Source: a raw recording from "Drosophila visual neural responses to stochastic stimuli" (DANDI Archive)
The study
The authors image neurons of the motion-detection circuit in the optic lobe of living fruit flies while the flies view visual stimuli. They alter ion channel expression in single cell types to ask how the timing of excitatory and inhibitory inputs bears on the speed tuning of motion detection.

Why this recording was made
It is one of many, from a control female with no manipulation listed, for comparison with flies whose Mi1 neurons were altered. Mi1 neurons, excitatory medulla inputs to the direction-selective T4 cells, carry GCaMP6f (brighter when calcium rises). One grey panel shows two-photon fluorescence (930 nm excitation). The clip is an excerpt, raw frames 633-1412 of 10105, with 4 averaged per frame: 195 frames, about 0.31 s apart, 0 to 59.69 s on the clip's own clock, assuming 13 Hz (the series header says 3 Hz, taken as an error). Averaging hides faster changes. What stimulus was shown, and when, is not stored. Scale is not recorded; orientation may be rotated or mirrored; no structure is labelled. Frames appear already motion-corrected, so black margins or jumps may occur; bleaching is uncorrected. Horizontal stripes or uniform flicker are probably stray stimulus light. Contrast is fixed. The clip was not chosen for its content and may be uneventful.

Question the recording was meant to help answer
How does calcium in unmanipulated Mi1 neurons behave over time during visual stimulation?

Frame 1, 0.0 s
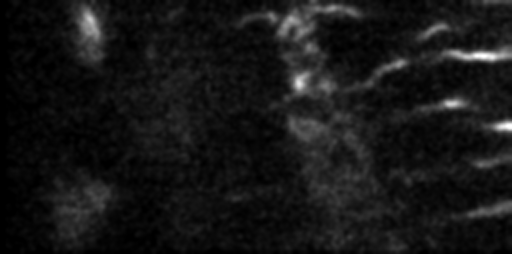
Mi1 neurons sit in the medulla of the fly's optic lobe, roughly one per column, so that together they map visual space. From other work, each has a cell body in the outer cortex and a neurite that runs inward, with arbors mainly in layers M1, M5 and M9/10. Photoreceptor signals reach Mi1 largely through L1, whose glutamate inhibits it. Light hyperpolarises L1, relieving that inhibition, so Mi1 depolarises to brightening, calcium enters, and its cholinergic terminals excite T4 dendrites in M10. The recording asks how this calcium signal behaves over time in unmanipulated cells, a baseline for judging altered channel expression.

Here GCaMP6f outlines several thin, roughly parallel neurites that approach a band of tangled arbors. Beyond it lie a very faint zone and then two separate patches of arbor. This may be the cell-body fibres leading to M1, then M5, then M9/10, but nothing is labelled and the order is my guess. Adjacent columns differ strongly in brightness: one patch is compact and bright, the other diffuse and dimmer, with almost nothing between them. That could reflect calcium, but also patchy expression or how the plane cuts each cell. One frame cannot separate these, so resting or responding remains undecided; changes over time will tell.

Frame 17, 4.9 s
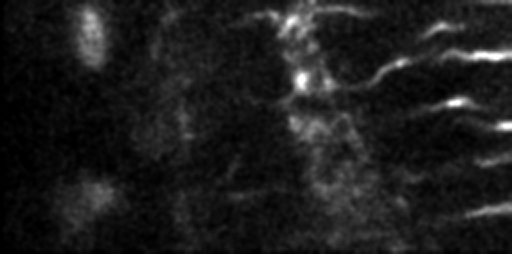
The Mi1 cells probably gain calcium in this interval, first and most clearly in the presumed M5 zone. M5 stays low until about 2.5 s, brightens by 2.8 s, dips at 3.4 s, then holds roughly 30% above its opening level and climbs further at 4.9 s. M1 follows the same course more weakly, while the cell-body fibres stay nearly level from 3.7 to 4.6 s. A rise in the arbors that the fibres do not share fits synaptic drive: if the visual scene brightened, less L1 inhibition would let calcium enter many columns at once.

The last step, at 4.9 s, is harder to read. Fibres brighten too, the compact deep terminal fills out, and thin processes sharpen or appear between the layers. That fits the brain shifting slightly through the focal plane, so movement explains at least part of this final jump. The differences between columns largely persist, which favours expression or plane of section over a passing response.

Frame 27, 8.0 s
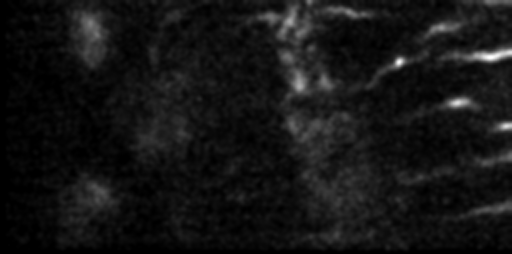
The Mi1 arbors hold raised calcium until 7.7 s and then probably start to lose it. M1 and M5 stay well above their opening levels, with frame-to-frame fluctuation, for about four to five seconds in all. By 8.0 s M1 drops by about a fifth within one frame, the bright M1 spots and the compact deep terminal fading with it. A darkening scene could do this: L1 would depolarise and release more glutamate, Mi1 would hyperpolarise, and calcium would be cleared in many columns together.

Focus contributes to the last frame. The fibres also lose more than a tenth, one neurite fades along its thin stretch while the swelling on it stays bright and sharpens, and M5 becomes a diffuse patch. Much the same neurite and terminal appearance was present briefly at 5.5 s, yet M1 and M5 were then much brighter. The same outline with dimmer arbors favours a calcium fall added to the focus shift. The column differences persist, still pointing to expression or plane of section.

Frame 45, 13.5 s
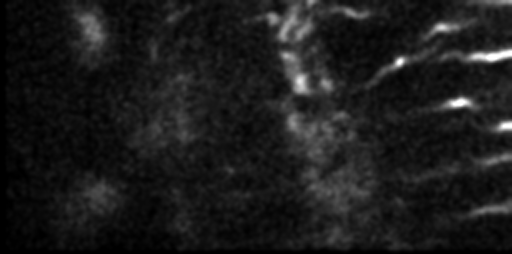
The Mi1 arbors lose calcium for about five seconds and then regain it abruptly. M1 and the presumed M5 zone remain dim from 8.3 to 13.2 s, faintest near 11.7 s, while the fibres lose much less. Between 13.2 and 13.5 s, within one frame, M1 brightens by about 40% and M5 by about half, against about a quarter in the fibres. A brightening scene could do this: less L1 glutamate would depolarise many columns together, and GCaMP6f is fast enough to report the calcium entry. The raised period that ended near 8 s also lasted roughly five seconds, so the cells may be following a stimulus that alternates.

Movement is a smaller rival. At 13.5 s the swelling sharpens and a curved process near M5 reappears, much as at 8.0 s, and the shared part of the rise could be a return to focus. However, M1 and M5 are brighter than at 8.0 s in that similar-looking plane. The deep terminals gain little at first.

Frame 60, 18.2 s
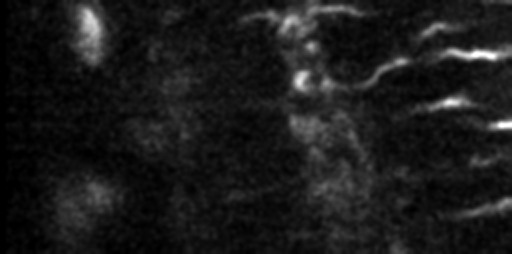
The Mi1 cells keep the calcium they gained at 13.5 s throughout this interval, and the signal spreads to the deep terminals. M1 and M5 fluctuate but stay clearly above the dim level of the preceding seconds until 18.2 s. The compact terminal builds more slowly, roughly doubling by 17.5 s, and the diffuse terminal also gains. A maintained rise in three layers fits continued relief from L1 inhibition, while the slower build-up at the terminals could mean that calcium accumulates there or that those columns are driven later.

Focus shifts are superimposed. Small joint dips of fibres and arbors come and go, and from 17.2 to 18.2 s the compact terminal gains a sharp edge while the swelling on one neurite fades and part of upper M1 resolves into discrete spots. Part of the terminal's gain may therefore be a new plane of section.

That plane shows one neurite running continuously into an M1 arbor, which supports reading it as a cell-body fibre supplying that layer.

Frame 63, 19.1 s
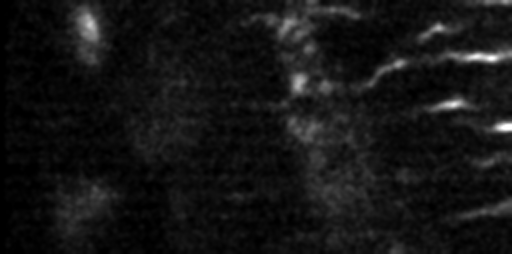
Calcium probably falls across the Mi1 arbors here, ending about five seconds of raised signal. The presumed M1 arbors, the M5 zone and both deep terminals each lose about a third over 0.9 s, while the cell-body fibres keep their paths and lose about a fifth. A focus shift large enough to dim three layers that much should usually reshape those thin fibres more. The fall also comes about ten seconds after the one near 8 s, and the rise at 13.5 s lies midway between them, so the cells may be following a regularly alternating stimulus. A darkening scene would do this as L1 again inhibits Mi1 and calcium is cleared from the arbors. Synaptic input reaches the arbors, so their calcium could change more than that of the fibres.

Some movement persists: the neurite entering M1 loses contrast near its arbor. The ring-like M1 profile shrinks to a compact spot, but dimming alone could hide its fainter rim. With no stimulus record, a light-driven fall remains an inference.

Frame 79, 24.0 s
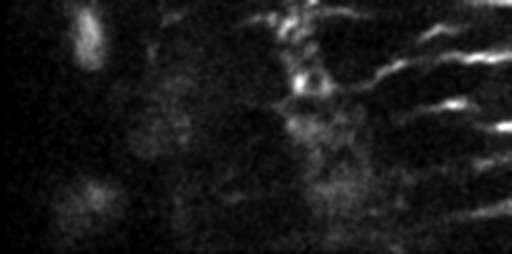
The Mi1 arbors stay low in calcium until about 22.5 s and then gain it rapidly. M1 and M5 remain near their dim level, with small fluctuations. Around 20 to 21 s the far end of the compact terminal brightens as one swelling's tail lengthens, which fits a change of plane, since M1 and M5 do not follow. At 22.5 s M1, M5 and the fibres all dip together, probably a brief loss of focus.

Recovery then goes well beyond the earlier level. M1 and M5 jump by 23.1 s, and by 24.0 s M1 is about 45% and M5 nearly 80% brighter than at 21.2 s, before the dip, while the fibres gain about a quarter. A gain concentrated in the arbors fits synaptic drive, with L1 releasing its inhibition as the scene brightens. It comes about ten seconds after the rise at 13.5 s, strengthening the case for an alternating stimulus. The M1 ring is visible again, as expected if its faint rim brightens with the rest of the arbor.

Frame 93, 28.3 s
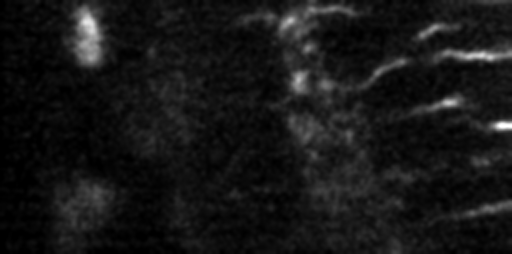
The Mi1 cells keep raised calcium for about five seconds, strongest in the deep terminals, and then begin to lose it in M1 and M5. The compact terminal climbs until 26.8 s, nearly half as bright again as at 24.0 s, while M1 and M5 stay roughly level. Between 27.7 and 28.3 s M1 and M5 drop by about a quarter and the M1 ring is reduced to two spots. The neurite entering M1 keeps its path and much of its brightness, so a large focus shift seems unlikely. The drop follows the one near 18.5 s by about ten seconds, as an alternating stimulus would produce, with L1 again inhibiting Mi1.

The deep terminals do not fall in step. The compact one dips at 27.4 to 27.7 s but is still bright at 28.3 s, while the diffuse one loses its brighter spot. Calcium may clear more slowly at that terminal, or it may belong to a column driven at a different time. A slight tilt of the brain could add to the difference.

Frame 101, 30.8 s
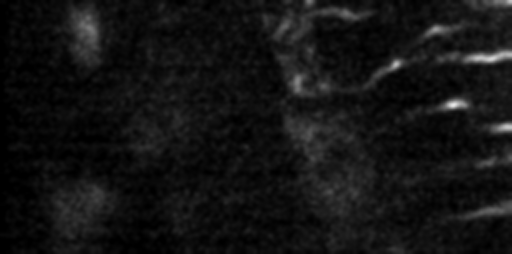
The Mi1 arbors settle to low calcium, with the compact deep terminal following later and more slowly than M1. M1 and M5 complete most of their fall by 28.9 s. The terminal loses more than half its signal between 28.3 and 30.8 s, passing its midpoint roughly half a second after M1, and its sharp inner end becomes soft and tapered. The fibres are almost as bright at the end as at the start, so the loss belongs mainly to the arbors. Renewed L1 inhibition could lower calcium in the whole cell while the terminal clears its larger load more slowly. GCaMP6f alone is usually faster than this, so prolonged terminal calcium or a differently timed column is more likely than indicator delay.

Focus also changes. The neurite entering M1 gains a bright spot along its path, the swelling on its neighbour becomes compact, and the upper M1 arbor turns from spots into thin strands. That movement probably contributes to the terminal's altered shape and to the last part of its loss.

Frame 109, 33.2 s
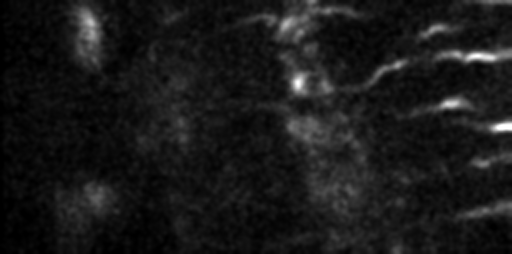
The Mi1 arbors begin another calcium rise at the end of this interval, after one brief brightening that looks like movement. At 31.1 s the compact terminal and the fibres flash up for a single frame while M5 does not gain, and fibre outlines change with them: one neurite's bright stretch reaches further toward M1 and its neighbour's swelling regains a tail. A momentary change of plane explains this better than calcium entry.

The later rise is different. From 32.6 to 33.2 s M1 and M5 each brighten by about half, against about a quarter in the fibres, and both deep terminals gain as well. A change greatest in the synaptic layers fits relief from L1 inhibition as the scene brightens. It comes about ten seconds after the rise at 23 s and twenty after that at 13.5 s, which brain movement has no obvious reason to match. Thin processes that appear just inward of M1 show that some focus change accompanies it.

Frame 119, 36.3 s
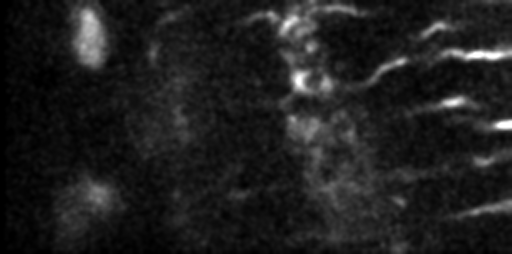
The Mi1 arbors gain calcium in all layers, extending the rise that began by 33.2 s. By 36.3 s M1 and M5 are about 40 to 45% brighter than at 33.2 s, and the two deep terminals have gained about 70 to 80% each, while the fibres gain less than a fifth. The compact terminal builds in steps, reaching a first peak at 34.8 s, weakening through 35.4 to 35.7 s, and then filling out evenly.

The neurite entering M1 and its neighbours largely keep their paths, so a gain concentrated in arbors fits synaptic drive, with L1 releasing its inhibition as the scene brightens. The terminals again keep growing after M1 is already high, as they did from 24 to 27 s.

Small focus shifts continue: at 36.3 s one dim fibre takes on a hooked outline and the curved process near M5 reappears. The M1 ring opens mainly because the whole profile brightens; its core stays at a similar fraction of the rim, so the ring is not a sign of one particular plane.

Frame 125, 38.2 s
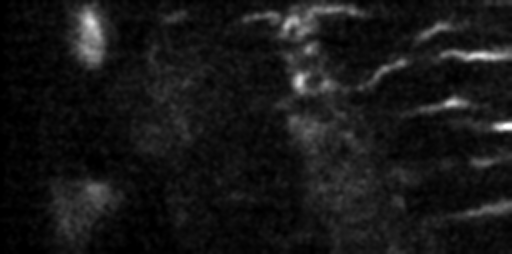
Calcium falls across the Mi1 arbors at the end of this interval, after about five seconds of raised signal. Until 37.8 s M1 and M5 stay high, and both deep terminals climb further, peaking near 37.5 s. Between 37.8 and 38.2 s M1 and M5 drop by about a quarter and a fifth. The ring-like M1 profile stays open and the fibres keep their paths and lose less, so a large focus shift is unlikely. A darkening scene could do this, with L1 glutamate again inhibiting many columns. The fall comes about ten seconds after that at 28.3 s, continuing the same rhythm.

The deep terminals begin to fade as well but remain far above their dim level. From about 37.5 s the compact one is uneven, with its signal concentrated toward one end. One neurite's tail toward M1 becomes clearer as its swelling shrinks, which fits slight movement. Several fibres and the space between cells also look a little darker, so a small focus change probably adds to the calcium fall.

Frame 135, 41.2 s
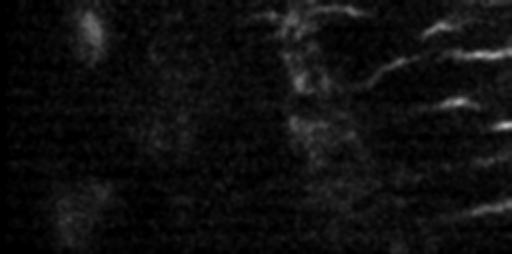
The Mi1 arbors complete their calcium fall, M1 and M5 first and the deep terminals later. M1 and M5 reach most of their new low level by 38.5 s, then change little until about 40 s. The compact and diffuse terminals lose about half their signal between 38.2 and 40.6 s, the compact one passing its midpoint more than half a second after M1. The brightest fibres hold most of their signal meanwhile. This repeats the order seen after 28.3 s: M1 calcium falls quickly as L1 inhibition presumably returns, and the terminals stay raised longer. Slower clearance at the terminals would produce this, as would columns whose stimulus ends later.

The last step, by 41.2 s, is different. Even the brightest fibres lose about a quarter, the neurite entering M1 becomes thin and faint, and its neighbour's swelling loses its tail. Losses along fibres together with altered outlines fit movement out of focus. Bleaching seems unlikely to dominate, since earlier losses reversed quickly.

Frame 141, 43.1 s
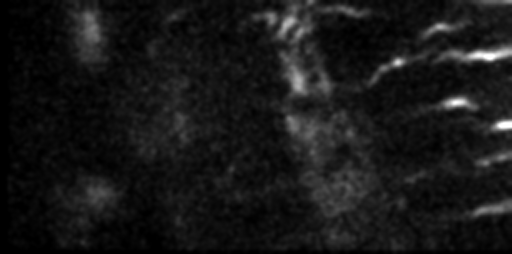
The Mi1 cells return to focus and then gain calcium in the arbors. Fibres, M1 and M5 are dim together near 42.2 s. By 42.5 s the neurite entering M1 regains a sharp bead and its neighbour's swelling brightens, while M1 and M5 have gained little. Synaptic drive should raise arbor calcium at least as early as that of the fibres, so this first step favours movement.

M1 and M5 then brighten strongly from 42.8 to 43.1 s, including the diffuse patch in neighbouring columns. Compared with 40.6 s, before the loss of focus, M1 and M5 are about 60% brighter, but the fibres only about a quarter. Refocusing alone would not favour the arbors so much, so relief from L1 inhibition probably drives this step. It arrives about ten seconds after the rise at 33.2 s, on the same rhythm. The compact deep terminal is weakest around 42.5 to 42.8 s and only partly recovers, again lagging M1.

This quick recovery confirms that bleaching did not dominate the earlier loss.

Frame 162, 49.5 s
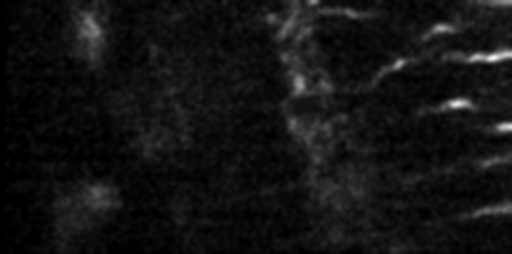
The Mi1 arbors hold raised calcium for about five seconds and then lose it, while the cells also swing through focus. M5 stays high from 43.1 to 48.0 s. Around 45.2 to 46.5 s the bead on the neurite entering M1 sharpens, its neighbour's swelling becomes compact and the compact terminal dims, yet M5 hardly falls, so this is a change of plane rather than an end of the response. Afterwards the bead softens and the compact terminal brightens to a peak near 48.3 s, probably from both refocusing and the terminals' usual slow build-up.

Between 48.0 and 48.9 s M1 and M5 then lose about a third, against less than a fifth in the fibres, and the terminals follow by 49.5 s. A calcium fall as L1 inhibition returns fits this, about ten seconds after the fall at 38.2 s. At 49.5 s the fibres resemble their outlines near 44 to 45 s, yet M1, M5 and the patch in neighbouring columns are dimmer than they were then, which supports calcium over focus.

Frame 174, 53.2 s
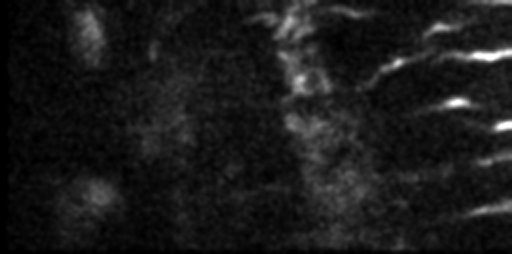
The Mi1 arbors stay low in calcium until about 52.6 s and then regain it abruptly. M1, the diffuse patch in neighbouring columns and M5 are dim throughout, and all structures reach a low at 52.0 to 52.6 s. By 53.2 s M1 is more than half as bright again as at 51.7 s, before that low, and M5 about 40% brighter, while the fibres gain about 30%. The deep terminals rise less at first. The main fibres largely keep their paths through the low and the recovery, so a large focus shift is unlikely. If the scene brightened, less L1 glutamate would depolarise many columns at once, and GCaMP6f could follow a rise within about 0.6 s. This is the fifth such rise at an interval of about ten seconds, counting from 13.5 s.

The fibres brighten as well, and the swelling's tail, the curved process near M5 and a process beside upper M1 become clearer, so movement contributes. This recovery also argues against bleaching as a main cause of the dim phases.

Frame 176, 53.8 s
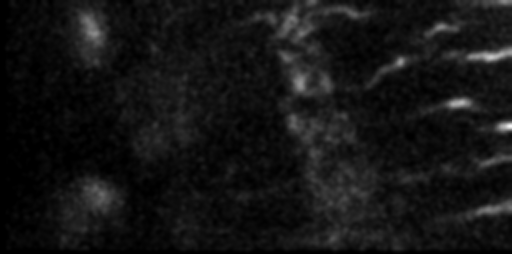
The Mi1 arbors keep much of the calcium they have just gained, while a brief loss of focus dims the whole field. By 53.8 s even the brightest fibres lose about 30% and the link along the neurite entering M1 nearly disappears, while M1 falls by about a quarter and M5 by less. A fall greatest in the fibres is the opposite of what synaptic inhibition should produce, so L1 inhibition returning so soon is unlikely. M1 also remains well over half as bright again as in its low at 52.0 to 52.6 s, whereas the fibres are back almost at their own low level. That contrast supports the 53.2 s rise as a real calcium rise in the arbors.

Both deep terminals hold their signal, and the compact one gains a brighter core. Upper M1 resolves into thin strands with a sharper process beside it. These changes fit a slight tilt or shift of the brain, with terminal calcium perhaps still building.

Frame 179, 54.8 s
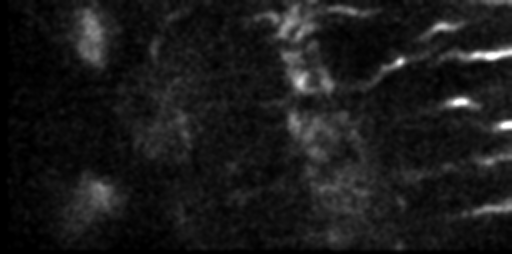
The Mi1 cells return to focus after the 53.8 s dip, with arbor calcium still raised. By 54.2 s, within one or two frames, the bead on the neurite entering M1, the main fibres, M1, the patch in neighbouring columns and M5 all brighten by about a third. Such a fast reversal, shared by fibres and arbors, shows that the dip was mainly movement and not a return of L1 inhibition. M1 and M5 then stay near the level they had at 53.2 s through 54.8 s, so the raised state has so far lasted about 1.6 s around that brief interruption. The deep terminals also gain modestly.

The outlines keep changing. The swelling's long tail toward M1 fades as a short outward one appears, the neurite's link to M1 fills in, and the curved process near M5 returns. The compact deep terminal loses its bright core but fills more evenly. These are changes of plane, and they set the limit on how finely calcium can be followed here.

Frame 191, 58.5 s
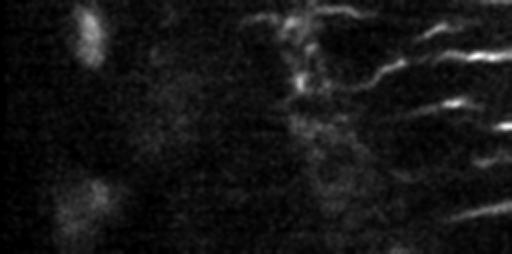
The Mi1 arbors hold raised calcium until about 57.8 s and then lose it. At 55.4 s M1, the compact deep terminal and most fibres fade together and recover by 56.0 s, as movement would cause. Calcium then appears to climb: M1, M5 and the compact terminal peak around 56.9 to 57.2 s, although the fibres brighten somewhat too.

From 57.8 to 58.5 s M1 loses about a third and M5 nearly 40%, while the fibres lose about a sixth and the M1 profile is reduced mainly to spots. The neurite's link stays continuous, so a large focus shift is unlikely. A calcium fall as L1 inhibition returns fits, after about five seconds of raised signal and about ten seconds after the fall near 48.5 s. The compact deep terminal stays comparatively bright, as it did just after M1 fell at 28.3 and 38.2 s, so a slower loss of terminal calcium is a recurring feature. The bead and swelling also change shape, so tilt may add to the difference.

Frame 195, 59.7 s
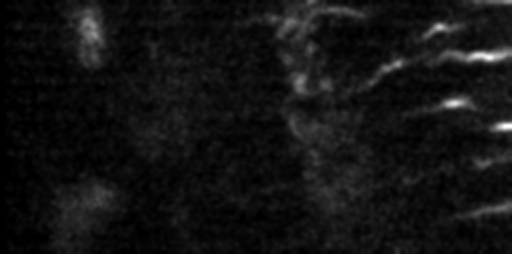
The Mi1 arbors stay low in calcium as the clip ends, and the deep terminals now join M1 and M5. M1 and the patch in neighbouring columns hold near their new low level through 59.1 s while both terminals fade. M1, M5, the terminals and several fibres then dim by 59.4 s, which could be movement alone. By 59.7 s the swelling has brightened again while the arbors stay low and the compact terminal is paler and uneven. Low arbors beside recovering fibres fit waning synaptic drive, with L1 inhibiting many columns, and the terminal's late decline repeats its earlier delay behind M1. The neurite's link fading near M1 shows that focus still matters.

Over the minute, these unmanipulated Mi1 cells show a repeated response: M1 and M5 alternate between about five seconds of raised and five of lowered calcium, roughly every ten seconds. A visual stimulus alternating at that rate probably drives it, but the record does not say what was shown.

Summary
Mi1 neurons carry brightness signals through medulla columns. From other work, light reduces L1's glutamate inhibition, Mi1 calcium rises, and its terminals excite T4. Here GCaMP6f shows probable cell-body fibres, arbors in presumed M1 and faint M5, and two deep terminals presumed to lie in M9/10.

Arbor calcium alternated through the minute, about five seconds high and five low. M1 and M5 rose near 13.5, 23, 33, 43 and 53 s, after a less distinct first rise near 3 s, and fell near 8, 18.5, 28.3, 38.2, 48.5 and 58.2 s. On average M1 was about 40% and M5 about 55% brighter in the high phases, the fibres only about 15%. The deep terminals joined in, usually rising and falling later than M1.

Brain movement added frequent brief changes, including dips of fibres and arbors together at 22.5, 42.2 and 53.8 s. It does not explain the rhythm: the main changes in fibre outline did not follow it. When high- and low-phase frames with similar fibre outlines and fibre brightness were compared, M1 was still about 20% and M5 about 37% brighter. The darkest areas changed little, so stray light is not the cause.

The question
The movie answers this in part. Unmanipulated Mi1 neurons show a repeated calcium rise and fall with a period of about 10 s, if the 13 Hz rate is right. A visual stimulus alternating every five seconds probably drives it, since a second control fly shows a similar period; another control shows it only weakly. Brightness itself, or a flickering or moving pattern alternating with a blank, could be the drive. Without stimulus timing, neither response delay nor tuning can be judged, and averaging to 0.31 s hides Mi1's faster kinetics. Movement makes the amplitudes approximate.

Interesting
1. The response is sustained. In other work Mi1 calcium jumped at a five-second light step and decayed to a plateau within two seconds (PMC6845231). Here M1 and M5 held or grew through the high phase. A flickering or moving pattern would keep exciting Mi1 and could explain this, but so could averaging and focus drift. I think the pattern is likelier, with low confidence. Comparing a plain light step with flicker, with timing recorded, would test it.

2. The compact terminal's calcium outlasted M1's, its midpoint lying about 0.3 to 0.9 s later at four of five falls. Slower calcium clearance at the terminal, a column driven later, or coupled movement could cause this. I favour a real delay, moderately. Imaging M1 and M10 of one identified Mi1 together, with a calcium-insensitive red protein to correct for movement, would separate these.

3. The M1 arbor forms a ring around a dark core. The core keeps a similar fraction of the rim's brightness in high and low phases, so the ring is probably lasting anatomy that shows best when calcium is high. Mi1 processes may encircle unlabelled partners; in larval medulla columns, Mi1 lies outside the R7 and R8 growth cones (PMC12346307). I am fairly sure of the ring, but not of its meaning. Volumetric imaging with a second marker for L1 or photoreceptors would test it.

